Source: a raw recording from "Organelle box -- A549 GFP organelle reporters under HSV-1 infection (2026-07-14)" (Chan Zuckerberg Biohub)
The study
Live A549 human lung adenocarcinoma cells, each well carrying one GFP-tagged organelle marker, are left uninfected or infected with mCherry-tagged herpes simplex virus 1 (HSV-1) at MOI 3 and imaged on a spinning-disk confocal every 3 hours.

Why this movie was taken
It is one of 32 infected fields (wells C6, D6) filmed with this marker, alongside 17 uninfected fields (A6, B6); it was not chosen for what it shows and may be uneventful. This field is in well D6, infected. Four panels show the same field: top left, GFP-tagged ATP1B3, a plasma membrane marker (maximum projection, which may not span the cells' whole depth); top right, label-free phase, one plane; bottom left, the virus's mCherry, which fills infected cells, one plane; bottom right, Hoechst (DNA), one plane. There are only 6 frames, at 0, 3, 6, 9, 12 and 15 h after virus was added; 0.351 µm per pixel. Cells can move, divide or detach unseen between frames. Fluorescence is shown at fixed contrast with gamma 0.7; the brightest parts can saturate. Bleaching, drift and focus are not corrected.

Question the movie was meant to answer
Do the plasma membrane marker, cell shape, nuclei and viral mCherry signal change over 15 h after HSV-1 is added, and if so, when and in which cells?

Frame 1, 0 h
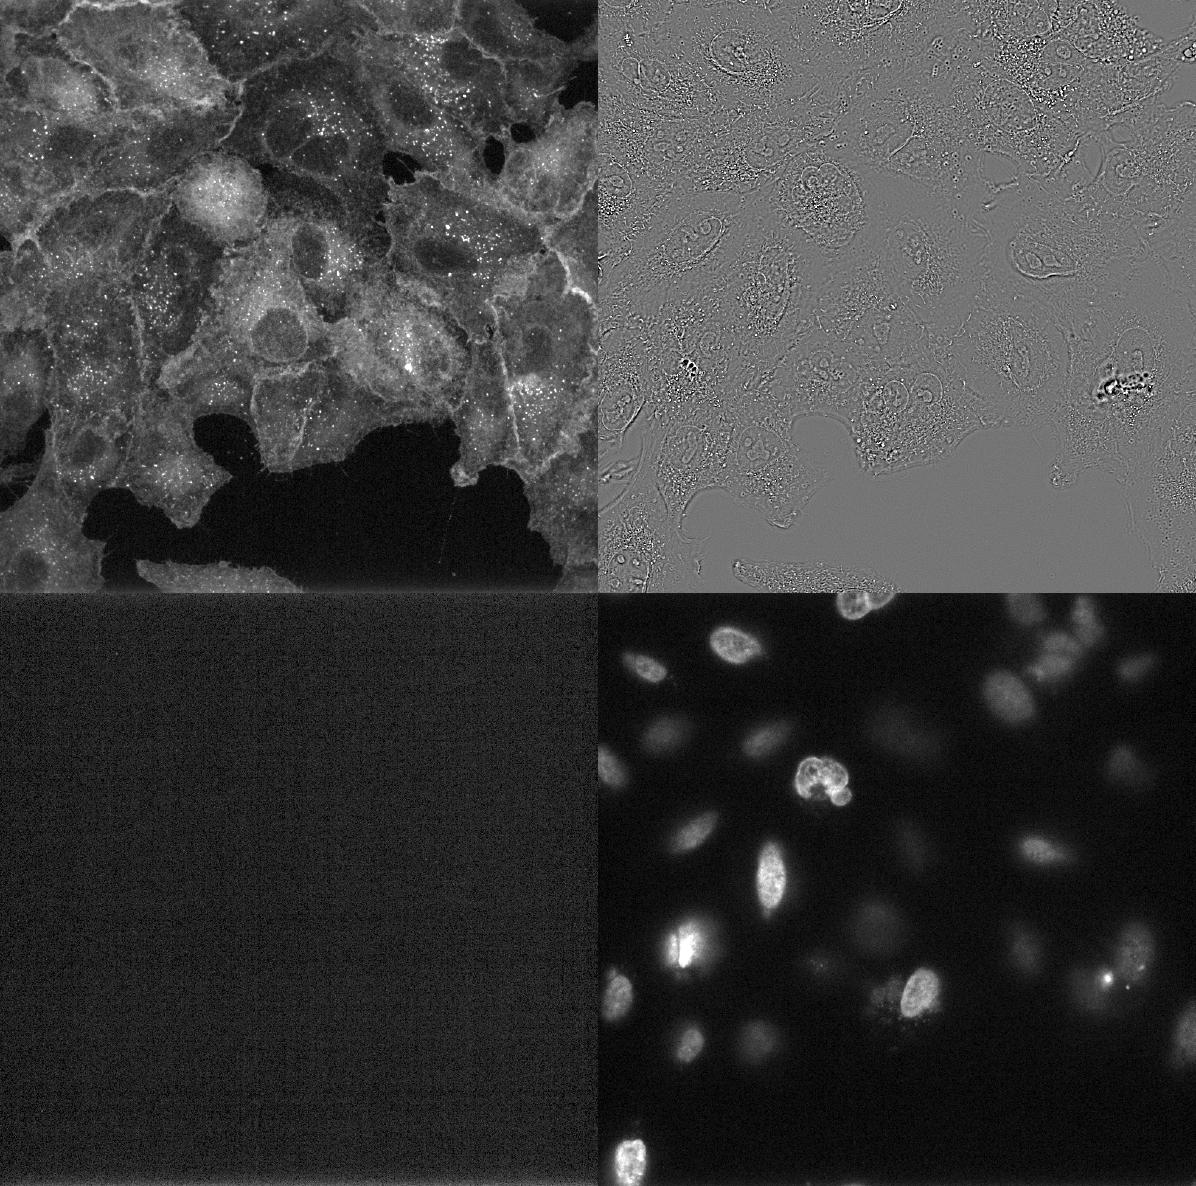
These A549 cells form an epithelial sheet, and HSV-1 has just been added to them. ATP1B3 is the β3 subunit of the Na⁺/K⁺-ATPase, the pump that maintains the cell's sodium and potassium gradients. It is made in the ER, travels through the Golgi to the surface and cycles through endosomes, so its GFP tag reports both the plasma membrane and membrane traffic. From other work, HSV-1 fuses with the host cell, sends its capsid to the nuclear pore, and expresses and replicates its genome in the nucleus over the following hours, while remodelling chromatin, cytoskeleton and membranes. The experiment asks when these effects appear, and in which cells.

For now the cells look uninfected. They are flat and joined, with ATP1B3 lining contacts and the ruffled, spiky edges facing the cell-free gap; its scattered puncta are probably endosomes or secretory carriers. Viral mCherry is at background, as expected before viral gene expression. Most nuclei are smooth ovals, though their Hoechst brightness partly reflects the single focal plane. Some abnormalities predate any viral effect: one rounder, ATP1B3-bright cell has a lobed nucleus with a small satellite, and near the right edge a compact Hoechst-bright body beside phase-dense granules may be the remnant of a dead cell. Farther left, a nucleus-sized Hoechst-bright body near similar granules is out of focus, so it could be a living, strongly stained nucleus.

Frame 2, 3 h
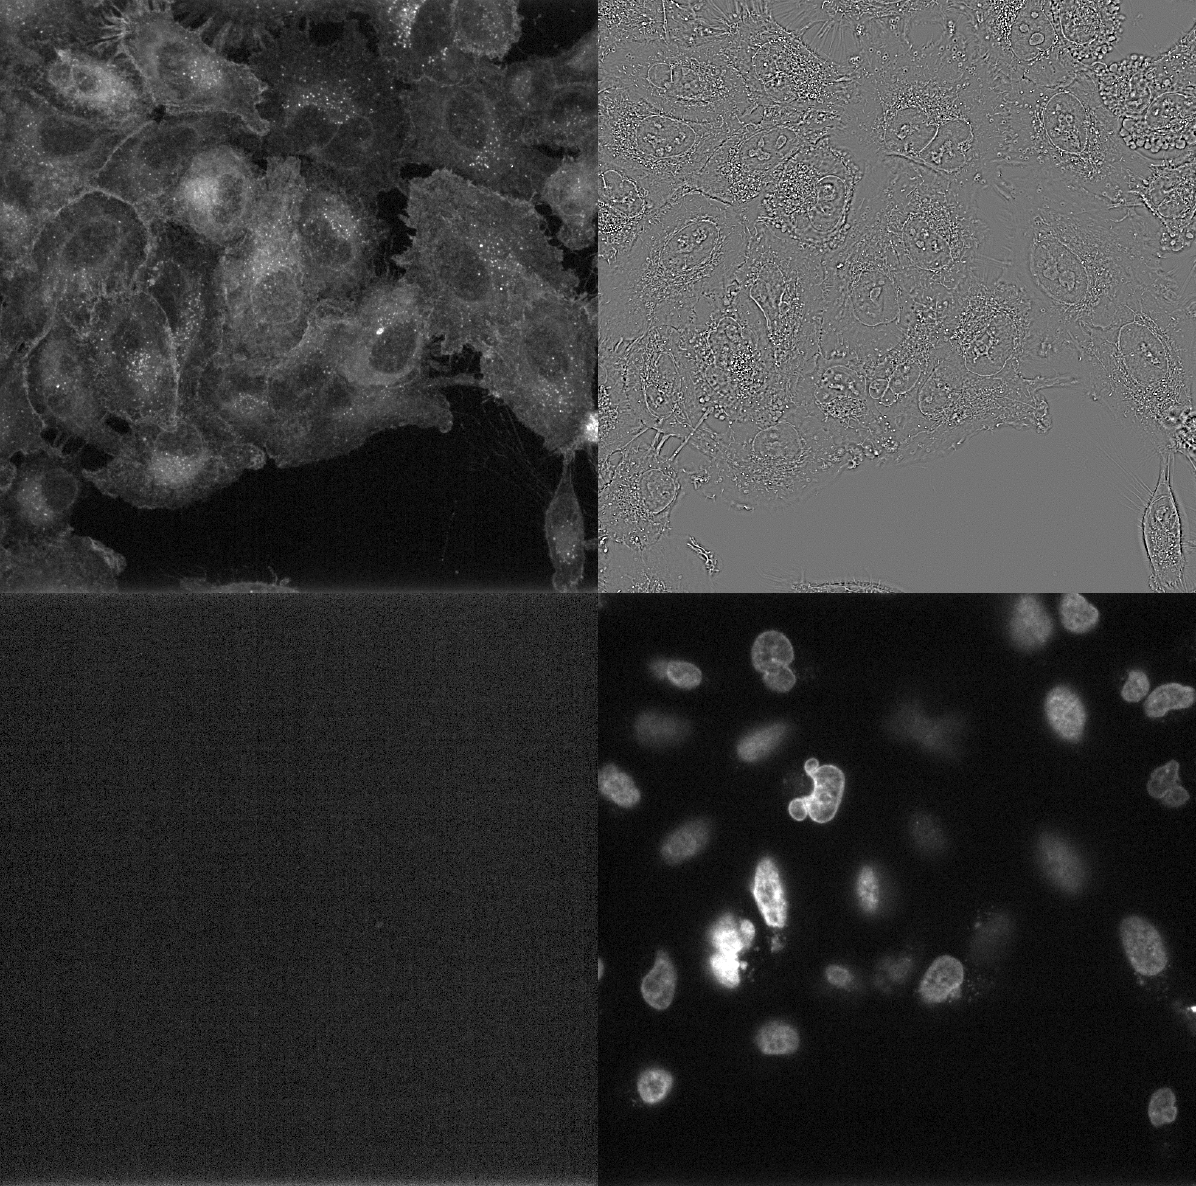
Parts of the sheet begin to loosen before any viral gene product is detectable. mCherry stays at background, so cells may already carry virus, but reporter expression is still below detection. The loss is local: cells still cover about 82% of the field against 84% at the start, while toward the upper right cells contract, bleb and turn coarsely granular in phase, and fine ATP1B3-positive retraction fibres span cell-free areas. A narrow spindle-shaped cell now sits in the gap, while other cells keep broad ruffled edges. Three uninfected fields instead spread into their gaps over these 3 h, which favours an early response to virus or inoculum, but one change this small could still be local motility or handling stress.

ATP1B3 is about 30% dimmer within cells, with fewer bright puncta. Uninfected cells also dim by 7–18%, so bleaching, focus or recovery from handling probably explains part of it; less endosomal or secretory cargo is possible.

Most nuclei stay oval. The already lobed nucleus is now C-shaped with two satellites and a thin bright outline, its hollow facing bright perinuclear ATP1B3, probably the Golgi or recycling endosomes. Nearby, the Hoechst-bright body is now seen as a large, blurred, lobed nucleus inside a flat, intact-looking cell, so it is more probably an unusual nucleus partly out of focus than a fragmenting one.

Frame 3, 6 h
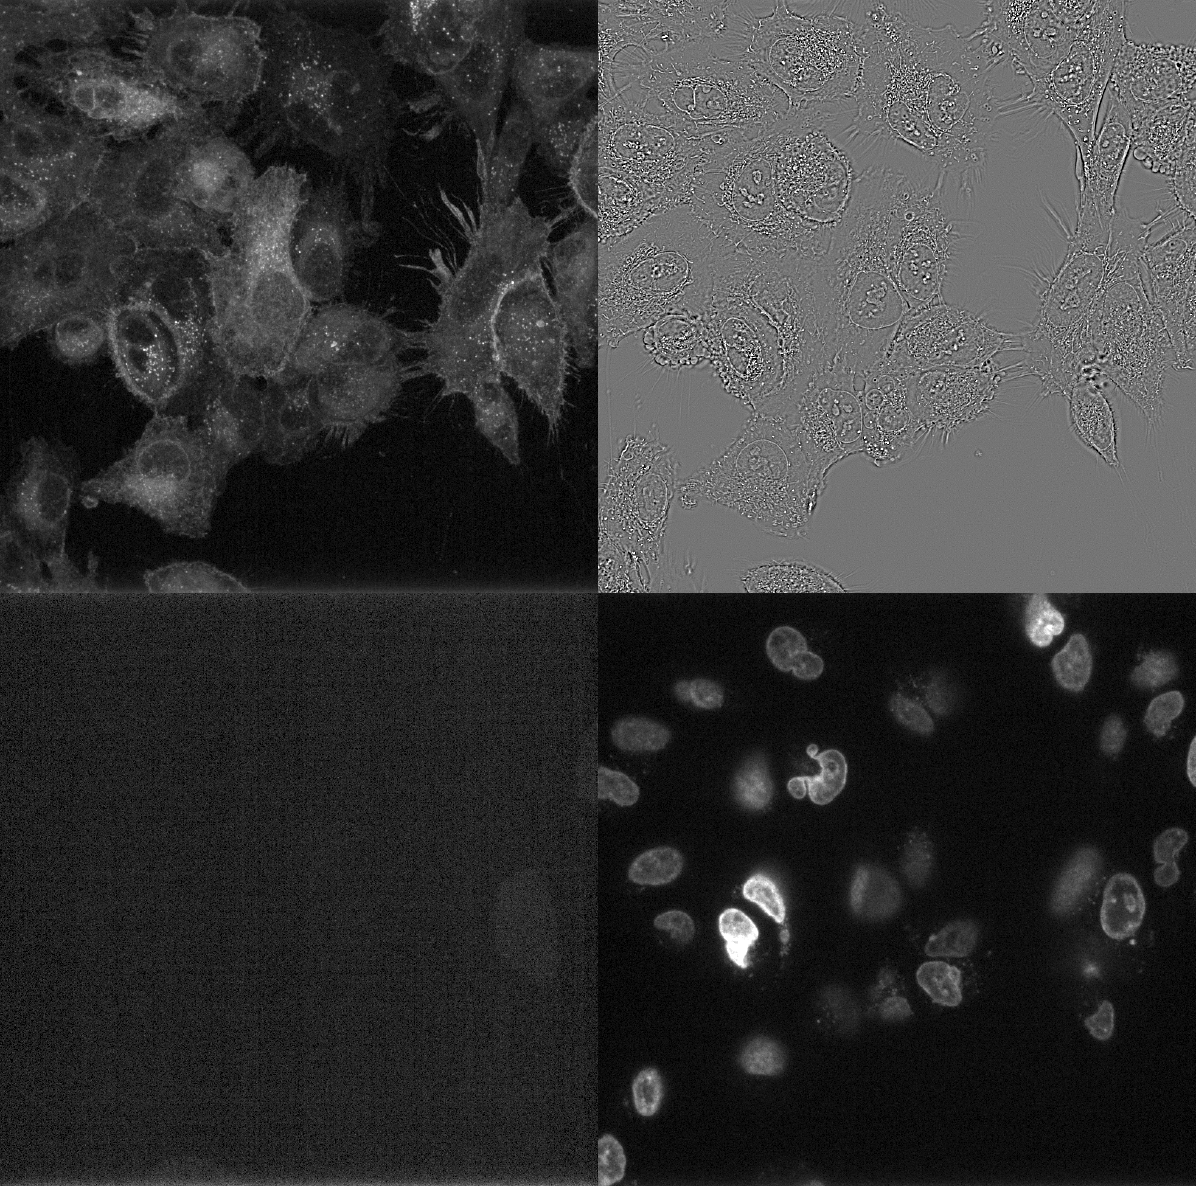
Viral gene expression is now detectable in three cells. One, at the right behind the spiky-edged cell, lies wholly in view; the others are cut by the right and bottom borders of the field. All are only just above background. In the complete cell the nucleus has changed in step: Hoechst is drawn into a thin rim with a few inner clumps around a dim interior. In other work, expanding HSV-1 replication compartments push host chromatin to the nuclear edge like this [PMC6832731], so viral DNA replication has probably begun. ATP1B3 is bright along the border with its neighbour, where two membranes may overlap.

The sheet keeps breaking apart, mostly in mCherry-negative cells, and cell cover falls to about 73% of the field. The broad lamella beside the infected cell has narrowed and left bundled retraction fibres. Uninfected sheets keep filling their gaps over the same hours, so ordinary motility or imaging stress is a poor explanation. Early infection below the reporter's detection limit is likely, though signals from infected neighbours could contribute.

The Hoechst-bright lobed nucleus is now in focus, smooth, and lies in a distinct ATP1B3-outlined cell. A curved nucleus beside it hints at one cell engulfing another. The C-shaped nucleus is largely unchanged, so it is not rapidly fragmenting.

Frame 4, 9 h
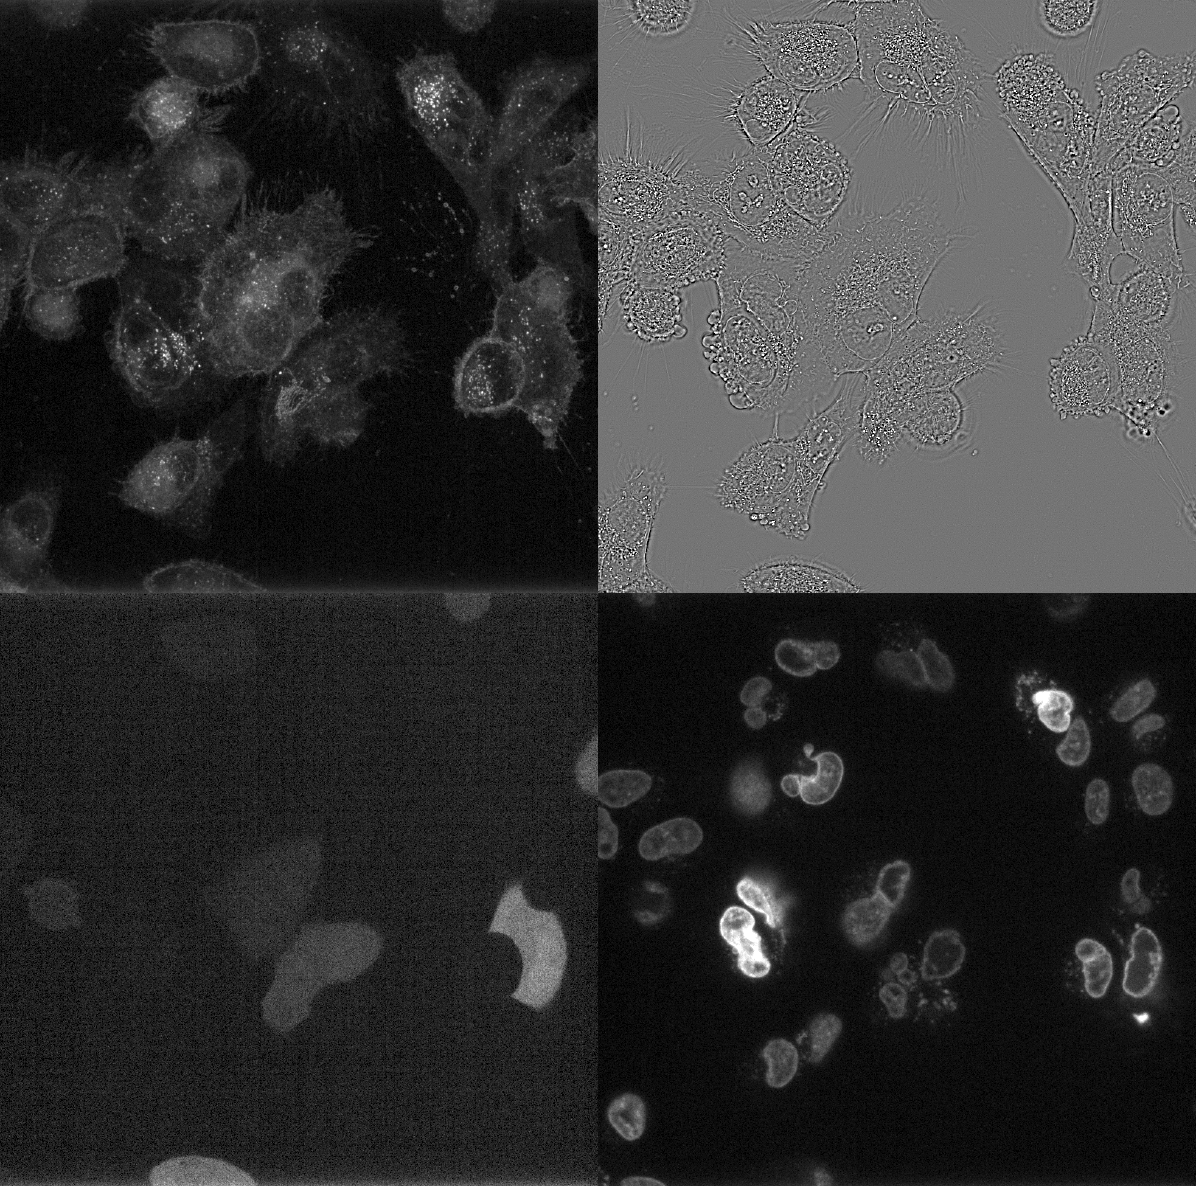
Infection has moved into strong but uneven viral expression. The complete cell that was faint at 6 h is now far brighter, and the two cells cut by the field's edges have also climbed. Weaker signal has newly appeared in others: a central pair, a small blebbing cell at the left, a faint upper cell and another at the top edge. Differences in viral dose, entry time or host response probably explain the stagger; in fibroblasts, too, HSV-1 expression varies between cells in both onset and rate [PMC6570482].

Nuclei change with expression. The brightest cell's chromatin is now a thin, partly beaded rim around a nearly empty interior, strengthening the case for a large replication compartment; several fainter mCherry-positive cells also have hollowed nuclei. The Hoechst-bright lobed nucleus has begun to hollow too, although its blebbing cell shows no mCherry, so chromatin can change before the reporter is detectable.

Cells keep contracting and rounding, and cover only about 62% of the field, while uninfected sheets are nearly closed by this time. Withdrawing edges leave ATP1B3-positive puncta in the gap, probably membrane left by broken retraction fibres. Rounding and blebbing also affect mCherry-negative cells, including one pressed into the brightest cell and ringed by ATP1B3, so neither requires detectable viral expression. The C-shaped nucleus remains stable.

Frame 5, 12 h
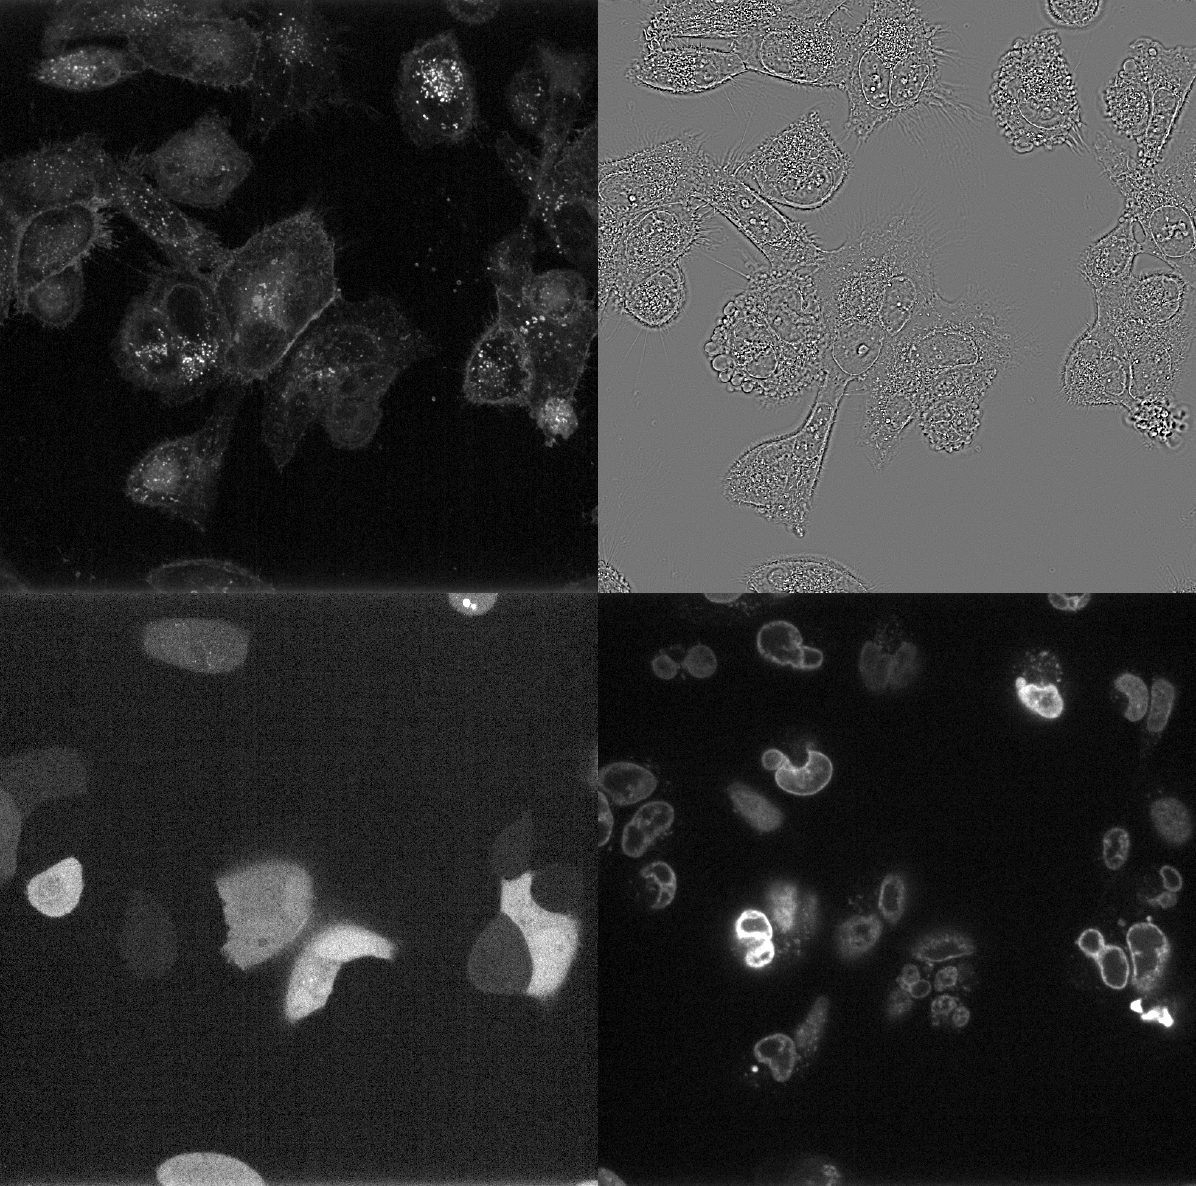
Viral expression is spreading through the field while the first cells keep accumulating product. mCherry in the earliest complete cell about doubles from 9 h, while it rises six- to eightfold in the central pair and about twelvefold in the small left-hand cell. The later cells are therefore catching up, partly because they started from so little. Faint signal also appears in previously negative cells. One is the rounded neighbour pressed into the earliest cell; it was probably already infected when it rounded up without detectable mCherry, and its nuclear lobes have now hollowed into rims. The Hoechst-bright nucleus in the blebbing cell has become clear hollow rings as faint mCherry appears there, consistent with viral replication displacing chromatin. The C-shaped nucleus lacks mCherry; the bright outline it has had since 3 h is more pronounced, so an outline alone cannot show infection.

Some positive cells contain mCherry puncta, possibly viral assemblies or lysosomal aggregates.

Shape still does not track expression: a bright central cell keeps its spread lamella, while a rounded neighbour is negative. ATP1B3 persists at infected-cell edges. Beside the earliest cell, a Hoechst-bright, mCherry-negative body of phase-dense granules resembles debris that has been near this cell since earlier frames. It is now larger and rich in ATP1B3 puncta, so it may be old debris with added membrane or a more recently dead cell.

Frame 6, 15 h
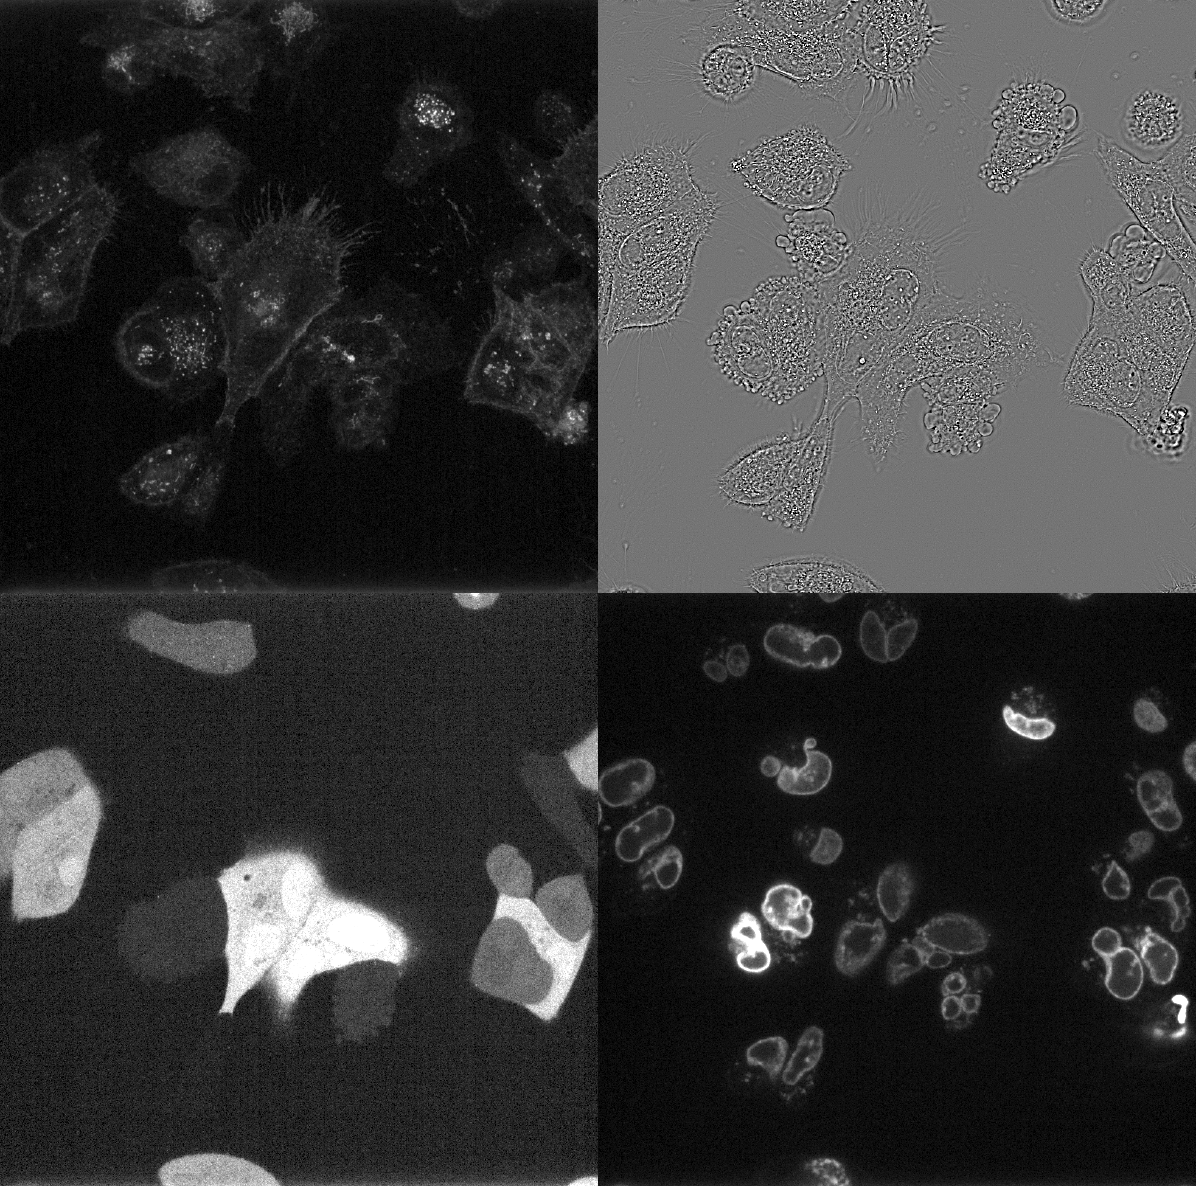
Viral expression is now intense in the central pair, where mCherry saturates the display in one cell and is brightest over the nuclei, through nuclear accumulation or simply greater cell thickness there. Their chromatin forms rims, yet both cells stay spread, with ATP1B3 at their shared border and on spiky edges. Faint mCherry also appears in a blebbing neighbour below.

At the left, the small bright cell no longer stands apart. Its small nucleus appears to lie within a spread neighbour that had no detectable mCherry at 12 h and is now bright throughout, and the ATP1B3 border between them is gone. Cell fusion, which four HSV-1 glycoproteins can drive, would explain this, although extensive syncytia are typical of particular mutant strains [PMC10892784]. Mixing alone cannot: the joined area holds about three times the small cell's earlier signal, so new expression must add to it. An adjoining cell, still separated by an ATP1B3 border, also brightened steeply, so overlap with rapid new expression remains possible.

Rounding still does not track mCherry: the narrow cell above the centre has collapsed into a blebbing, mCherry-negative body. The cell with the C-shaped nucleus also stays negative. Most well-defined nuclei are now rimmed, including mCherry-negative ones, whereas almost none are in uninfected fields at this time, so focus alone is unlikely to explain it. ATP1B3-positive fibres litter the gap, and the earliest infected group shows ATP1B3 in irregular internal strands, suggesting altered trafficking or folded, overlapping membranes.

